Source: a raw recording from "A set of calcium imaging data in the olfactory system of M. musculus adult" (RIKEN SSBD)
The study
In vivo two-photon GCaMP imaging of the adult mouse olfactory system, from sensory neurons to mitral/tufted (M/T) cells. The collection compares activity during nasal airflow (natural breathing, artificial sniffing or continuous flow) and during odors at several dilutions.

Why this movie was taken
It is one recording of that series, the odor valeraldehyde at 1:1000 with periodic airflow, one artificial sniff per 0.6 s (odor, dilution and airflow inferred from labels; the sniff period also from the series' signals). It shows the olfactory bulb, inferred to be M/T cell dendrites in glomeruli; GCaMP variant not recorded. Both panels show the same 509 x 24 µm strip (0.66 µm per pixel, enlarged 3x). Top: fluorescence (gray, fixed contrast). Bottom: dF/F against the mean of 41-46 s, blurred by 4 µm: black no change, red +30%, yellow +80%, white +150% or more, blue -25%, cyan -50%. Frames are 0.106 s apart, each the mean of 3 scans, covering 41.0-60.8 s of a 315 s recording. The first of six odor presentations is put at about 48 s, inferred from signal timing in sampled trials of the series; no stimulus or breathing trace exists. Motion, bleaching and detector offset are not corrected. It was not chosen for its content and may be uneventful.

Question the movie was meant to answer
Does fluorescence change along the strip around the inferred odor time, where and when, and does it follow the sniff rhythm?

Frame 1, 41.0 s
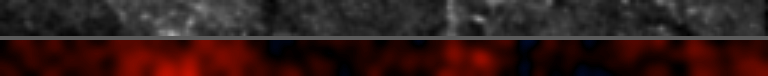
The strip crosses the glomerular layer of a mouse olfactory bulb, where the signal probably comes from GCaMP in the apical dendritic tufts of mitral and tufted (M/T) cells. In each glomerulus, axons of sensory neurons sharing one odorant receptor release glutamate onto these tufts. Depolarization, helped by coupling among sister M/T cells, lets calcium in, while periglomerular and granule-cell inhibition limits and times the response. From other work, airflow alone drives sensory axons in about half of all glomeruli and M/T dendrites in more [reviewed in PMC13116878], so sniffing alone can pace M/T cells. Here artificial sniffs come every 0.6 s, and valeraldehyde, expected near 48 s, should show which glomeruli add an odor response, are suppressed, or shift their timing within the sniff.

Before odor, the tufts are already unevenly active. A brighter, textured territory about 100 µm wide, plausibly one glomerulus, averages about 13% above its own baseline mean and reaches 20-25% in places; a bright process and a smaller patch beside it are also raised, while the neuropil between them is near its mean. This patchwork suggests that calcium is changing glomerulus by glomerulus, probably with airflow or spontaneous bursts. Because the baseline averages over many sniffs, a sniff-driven peak would look like this, but one frame cannot establish rhythm.

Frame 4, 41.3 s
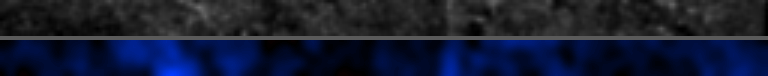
The tufts' calcium drains as the earlier transient ends, probably because sniff-driven input pauses and periglomerular and granule-cell inhibition cuts depolarization short, letting pumps and exchangers clear calcium. The roughly 100 µm glomerulus falls from about 13% above its mean to about 11% below it in 0.3 s, mostly after 41.1 s. This is half a sniff period, as expected for the falling side of a sniff-paced cycle, but one fall is not yet a rhythm.

The territories do not move together. The one at the far end of the strip strengthens to about 12% at 41.1 s, while the large glomerulus is already slightly weaker, and is still just above its mean at 41.2 s before dropping. The neuropil between them changes only a few percent. Glomeruli therefore seem to differ in both the depth and the timing of their modulation, perhaps through different receptor input or local inhibition. Structures hold their lateral positions, and this unevenness argues against a uniform brightness change, though axial tissue movement could still contribute.

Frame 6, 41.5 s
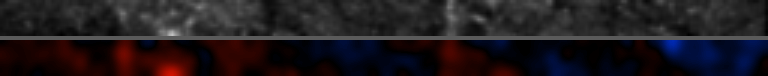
The M/T tufts of the large glomerulus are being driven again. Calcium stays low through 41.4 s, then rises by 41.5 s from about 9% below its mean to 6% above, most strongly in a compact spot about 15 µm across, locally above 20%, perhaps a thick dendrite or dense tuft branch. A rise within about 0.1 s suggests a synchronized burst of sensory-neuron glutamate, probably amplified by coupling among sister cells. It begins about 0.5 s after the earlier high state, close to the 0.6 s sniff period, so sniff pacing gains support, though further cycles are needed.

The bright process and the tissue beside it rise in the same frame, but the far-end territory is still about 5% below its mean. That territory also strengthened later last time, so its lag may be a real phase difference, perhaps from slower receptor input or longer local inhibition. Such a staggered rise is harder to explain by one shared tissue movement.

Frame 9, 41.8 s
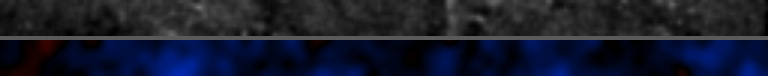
The M/T tufts complete another cycle. The large glomerulus peaks at 41.6 s about 11% above its mean, with its compact spot near 16%, weakens by 41.7 s, and sits about 8% below its mean at 41.8 s. This peak comes about 0.6 s after the earlier high state, one sniff period, which strengthens the case for airflow-paced sensory input cut short by periglomerular and granule-cell inhibition. Odor is not yet expected.

The bright process peaks with the large glomerulus. The far-end territory only climbs back to about its mean at 41.6 s, so it catches up late and weakly, and in this cycle it does not outlast the others.

Calcium then falls within 0.1 s, by about 12% in the large glomerulus but only 2-6% in the other territories and the neuropil between them. The fall is therefore deepest where airflow drive was strongest, as expected when synchronized input stops and calcium is cleared. Axial movement with each pulse could still add to it.

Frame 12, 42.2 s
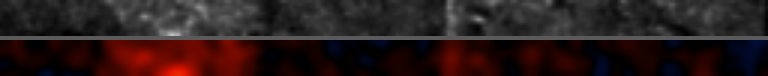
The M/T tufts of the large glomerulus are driven through a third cycle. Calcium bottoms out near 42.0 s, about 13% below its mean and 16% in the compact spot, recovers to the mean at 42.1 s, and by 42.2 s is about 14% above it, with parts of the spot near 30%. High states near 41.0, 41.6 and 42.2 s match the sniff period, so airflow pacing before odor is now well supported. The peak slightly exceeds the last one, perhaps through stronger recruitment of sister cells, although 0.1 s sampling could have missed the earlier maximum.

The last step stops at the glomerulus's borders while the adjacent neuropil stays near its mean, as expected for receptor-specific input and hard to explain by movement alone. The bright process rises with it.

The far-end territory is again late, still about 9% below its mean at 42.1 s and only back to its mean at 42.2 s. Its delayed onset has now recurred over successive cycles, which favours a real phase difference.

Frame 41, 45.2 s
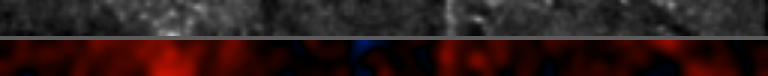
The M/T tufts keep following the airflow, with no lasting rise in calcium before odor. The large glomerulus is high near 44.1, 44.6 and 45.2 s and about 12-13% below its mean at 44.4 and 44.9 s. The current peak is five sniff periods after 42.2 s and no stronger, so the rhythm has held without building up.

A territory about 70 µm wide, between the bright process and the far end, steps out of phase in the last two cycles. Until about 44.2 s it moved weakly with the large glomerulus; now it rises to about 10% above its mean, 15% or more in patches, at 44.4-44.5 and 44.9-45.0 s, in that glomerulus's trough and early rise. Its peak leads by roughly 0.15 s, so it is shifted rather than exactly opposite. Its M/T cells may receive input shaped differently by inhibition, since other work finds tufted and mitral cells locked to different sniff phases [PMC7378796]. Axial movement may also bring different tissue into focus, because the effect comes and goes.

The far-end territory stays raised about one frame longer at 44.2 and 44.8 s, supporting its lag, although not every cycle shows it.

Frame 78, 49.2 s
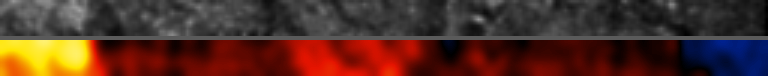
The first odor-like response appears: sensory input now drives M/T tufts that were only weakly sniff-modulated before. A territory at the near end, beyond the large glomerulus, had swung only about 5% either way with each sniff. It climbs from about 4% below its mean at 49.0 s to about 80% above it at 49.2 s, over 100% in places, with a sharp edge. This far exceeds any earlier sniff peak, and tissue movement would hardly confine it to one territory. Its receptor probably binds valeraldehyde, and glutamate release plus sister-cell coupling would recruit the tuft together.

A second territory, about 90 µm wide, rises about 24%, up to 32% in places. I had called this neuropil between glomeruli; it is better read as a glomerulus with very weak airflow drive.

The large glomerulus reaches only 12%, within its usual range, so it is not yet visibly recruited; one frame cannot show whether it will respond later. The far end is still about 8% low, which may be its usual lag rather than suppression.

Ordinary cycles continued until 49.0 s, and the jump falls on the next sniff's expected rise, so odor probably arrived with that sniff.

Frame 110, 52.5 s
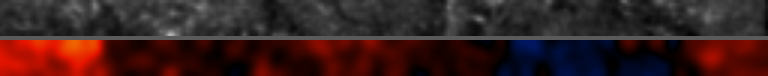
Odor-like input sweeps through the whole strip and then leaves each glomerulus with a different aftermath. Within 0.2 s of the near-end onset every territory joins. The large glomerulus reaches about 130% above its mean, while the near end, the middle territory and the 70 µm territory pass the 150% display limit in places; the far end, last to join, reaches 80-100%. Bright process and inter-glomerular tissue rise 50-95%. Calcium peaks twice, near 49.4 and 50.0 s, dipping between, so two successive sniffs carry the burst. Stable lateral positions, sharp borders and staggered onsets argue against movement or a light artifact. Valeraldehyde probably activates many receptors at this strength, though spread among glomeruli or out-of-focus light could add to it.

The burst collapses within about half a second after 50.2 s, through odor clearance, receptor adaptation or recruited inhibition. The large glomerulus is 15% below its mean by 50.9 s and back on its airflow rhythm, with one larger peak of 24% at 51.8 s. The near end falls to about 6% by 51.0 s, then rebuilds in sniff-locked pulses of 12%, 24% and 42% at 51.3, 51.8 and 52.4 s.

The far end decays more slowly, still averaging 18% up at 51-52 s, which suggests prolonged excitation. From 51.6 s the middle territory shows new 10-14% peaks in the large glomerulus's troughs. The 70 µm territory settles about 3% low, too little to claim suppression.

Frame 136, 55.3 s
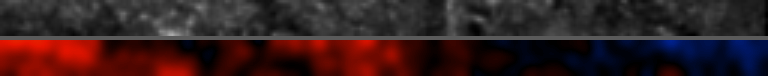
The near-end glomerulus still carries odor-like excitation, and its sniff-locked pulses have levelled off after rebuilding. Its M/T tufts peak at 41-47% on each sniff from 53.1 to 54.8 s, up to 70% in places, against 42% at 52.4 s, fall only to 5-7% between, and reach about 21% on the rise at 55.3 s. Steady receptor adaptation alone would not give a rebuilt plateau, so recovery from inhibition or fluctuating input is more likely. At 55.0 s these tufts remain about 26% up while the large glomerulus is already back at its mean, perhaps because receptor activation outlasts the airflow-driven input.

The large glomerulus keeps its usual swing. The middle territory peaks in its troughs at 14-19%. The bright process dims at those moments, but it did so equally before odor, when the middle territory had almost no rhythm. A focal shift alone is therefore unlikely, and delayed or inhibition-timed M/T input fits better.

The far end peaks at 17-24% at 53.6 and 54.3 s but falls about 9% below its mean at 55.2 s, so its slow excitation has faded. The territory beside it briefly regains an out-of-phase rise of about 7% at 53.9 s, weaker at 54.7 s.

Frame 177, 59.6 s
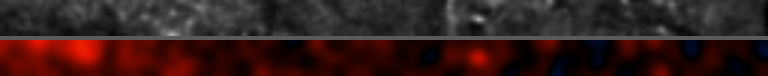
The near-end glomerulus still fires with each sniff, but its odor-like excitation has weakened. Its M/T tufts peak at 31% at 55.4 and 56.0 s, decline to 18% by 57.8 s, and reach only 23% and 18% near 59.0 and 59.6 s, against 42-47% before 55 s; they fall back to about their mean between pulses. Odor probably cleared while airflow continued, or receptor adaptation or inhibition deepened; without a stimulus trace I cannot separate these. Recovery is incomplete, since these tufts swung only about 5% either way before odor.

They again stay raised, at about 9%, at 58.6 s, after the large glomerulus has dropped below its mean, which supports the longer-lasting activation proposed at 55.3 s. The large glomerulus keeps its swing, with one weak peak at 59.0 s.

The middle territory still peaks at 14-16% in both of that glomerulus's latest troughs. Its rhythm stays nearly opposite after the near-end response has more than halved, so the two aftermaths are separable. The far end's neighbour shows only a weak 4% rise at 58.9 s, so lasting recovery of its earlier phase shift is not shown.

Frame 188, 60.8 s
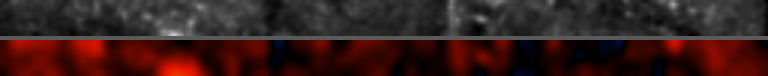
The near-end glomerulus ends the movie with its valeraldehyde-like response mostly faded but its sniff-locked pulses still larger than before odor. Its M/T tufts peak at about 14% at 60.2-60.3 s and 13% in the last frame, below the 18% near 59.6 s, and fall to about their mean or slightly below at 60.0 and 60.5 s. They outlast the large glomerulus only slightly at 60.4 s, so the prolonged activation has shrunk too. Odor clearance, adaptation or inhibition would each fit.

The large glomerulus keeps its airflow-paced 0.6 s swing, reaching 11-13% and locally above 30% in its compact spot. The far end is still about 5% up at 60.4 s after that glomerulus has dropped, another sign of its lag. Its neighbour rises about 5% at 60.6 s, a weak out-of-phase peak that movement could explain. The middle territory again peaks near 17% in the large glomerulus's trough, a timing it acquired only after the burst.

Overall, airflow paces several glomeruli throughout. From 49.1 s an odor-like burst of two sniffs recruits the whole strip, and afterwards the near end, the middle and, briefly, the far end keep altered activity. A single presentation without a stimulus trace cannot prove odor caused it.

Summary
In each glomerulus, sensory-neuron glutamate depolarizes M/T tufts, while local inhibition and calcium clearance shape the fall. From 41 s to the end, outside the odor-like burst, the large glomerulus repeats a 0.6 s airflow cycle, swinging about 10-15% either side of its mean. The far end follows about 30 ms later on average before odor and about 60 ms later afterwards.

At 49.1 s the near-end glomerulus, until then swinging only 5% either way, switches on, and within 0.2 s every territory along the strip joins. The large glomerulus rises about 130%, and the near end, the middle territory and the 70 µm territory beyond the bright process pass the 150% display limit in places; the far end, last to join, rises 80-100%. Tissue between glomeruli rises 50-95%. The burst peaks on two successive sniffs, near 49.4 and 50.0 s, and collapses by about 51 s.

The aftermath differs between glomeruli. The large one is back on its airflow rhythm within a cycle or two. The near end rebuilds sniff-locked pulses to 41-47% at 52.4-54.8 s, which fade to about 13% by 60.8 s. The far end stays raised for about two seconds. The middle territory keeps a 10% rise and a new rhythm nearly opposite to the large glomerulus. A strong first input probably recruits inhibition or adapts receptors, after which a weaker drive returns in some glomeruli.

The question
Yes, fluorescence changes along the whole strip, from 49.1 to about 50.6 s, roughly a second after the inferred onset; nothing comparable occurs in the preceding eight seconds, when no territory averages more than about 16% above its mean. Near-end tufts lead and the far end trails by about 0.2 s. The change follows the sniffs: large-glomerulus peaks recur every 0.6 s, the burst has two peaks about 0.6 s apart with a dip at 49.7 s, and later near-end pulses keep the same period. Peak sizes in the brightest tufts are cut off by the display. Without stimulus or breathing traces, odor cause and offset, and exact sniff phase, remain unproven.

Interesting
1. A shared two-sniff burst ends almost everywhere by 51 s, yet the near end then rebuilds over three sniffs to a plateau. Simple adaptation fits poorly; recovery from inhibition, or changing odor delivery, could explain it. The pattern is clear here, its cause is not. Compare all six presentations with an odor-sensor trace, and image sensory terminals with and without GABA-B blockade.

2. Airflow drive does not predict what odor leaves behind: the strongly paced large glomerulus joins the burst but returns to its old rhythm, while the weakly paced near-end and middle territories stay changed. Receptors may differ in pressure sensitivity and odor affinity. Moderately sure, from one odor. Test clean-air flow rates and several odor dilutions on the same glomeruli.

3. The middle territory gains a near-antiphase rhythm only after the burst, although the airflow rhythm of the bright process is unchanged, so a focal shift alone is unlikely. Mitral and tufted cells lock to different sniff phases in other work [PMC7378796], so inhibition-timed mitral input is one possible source. The far end's lag is small but consistent; its neighbour's early, intermittent phase shift is weak and could be movement. Faster volumetric imaging with a calcium-insensitive marker and a pressure trace would test this.

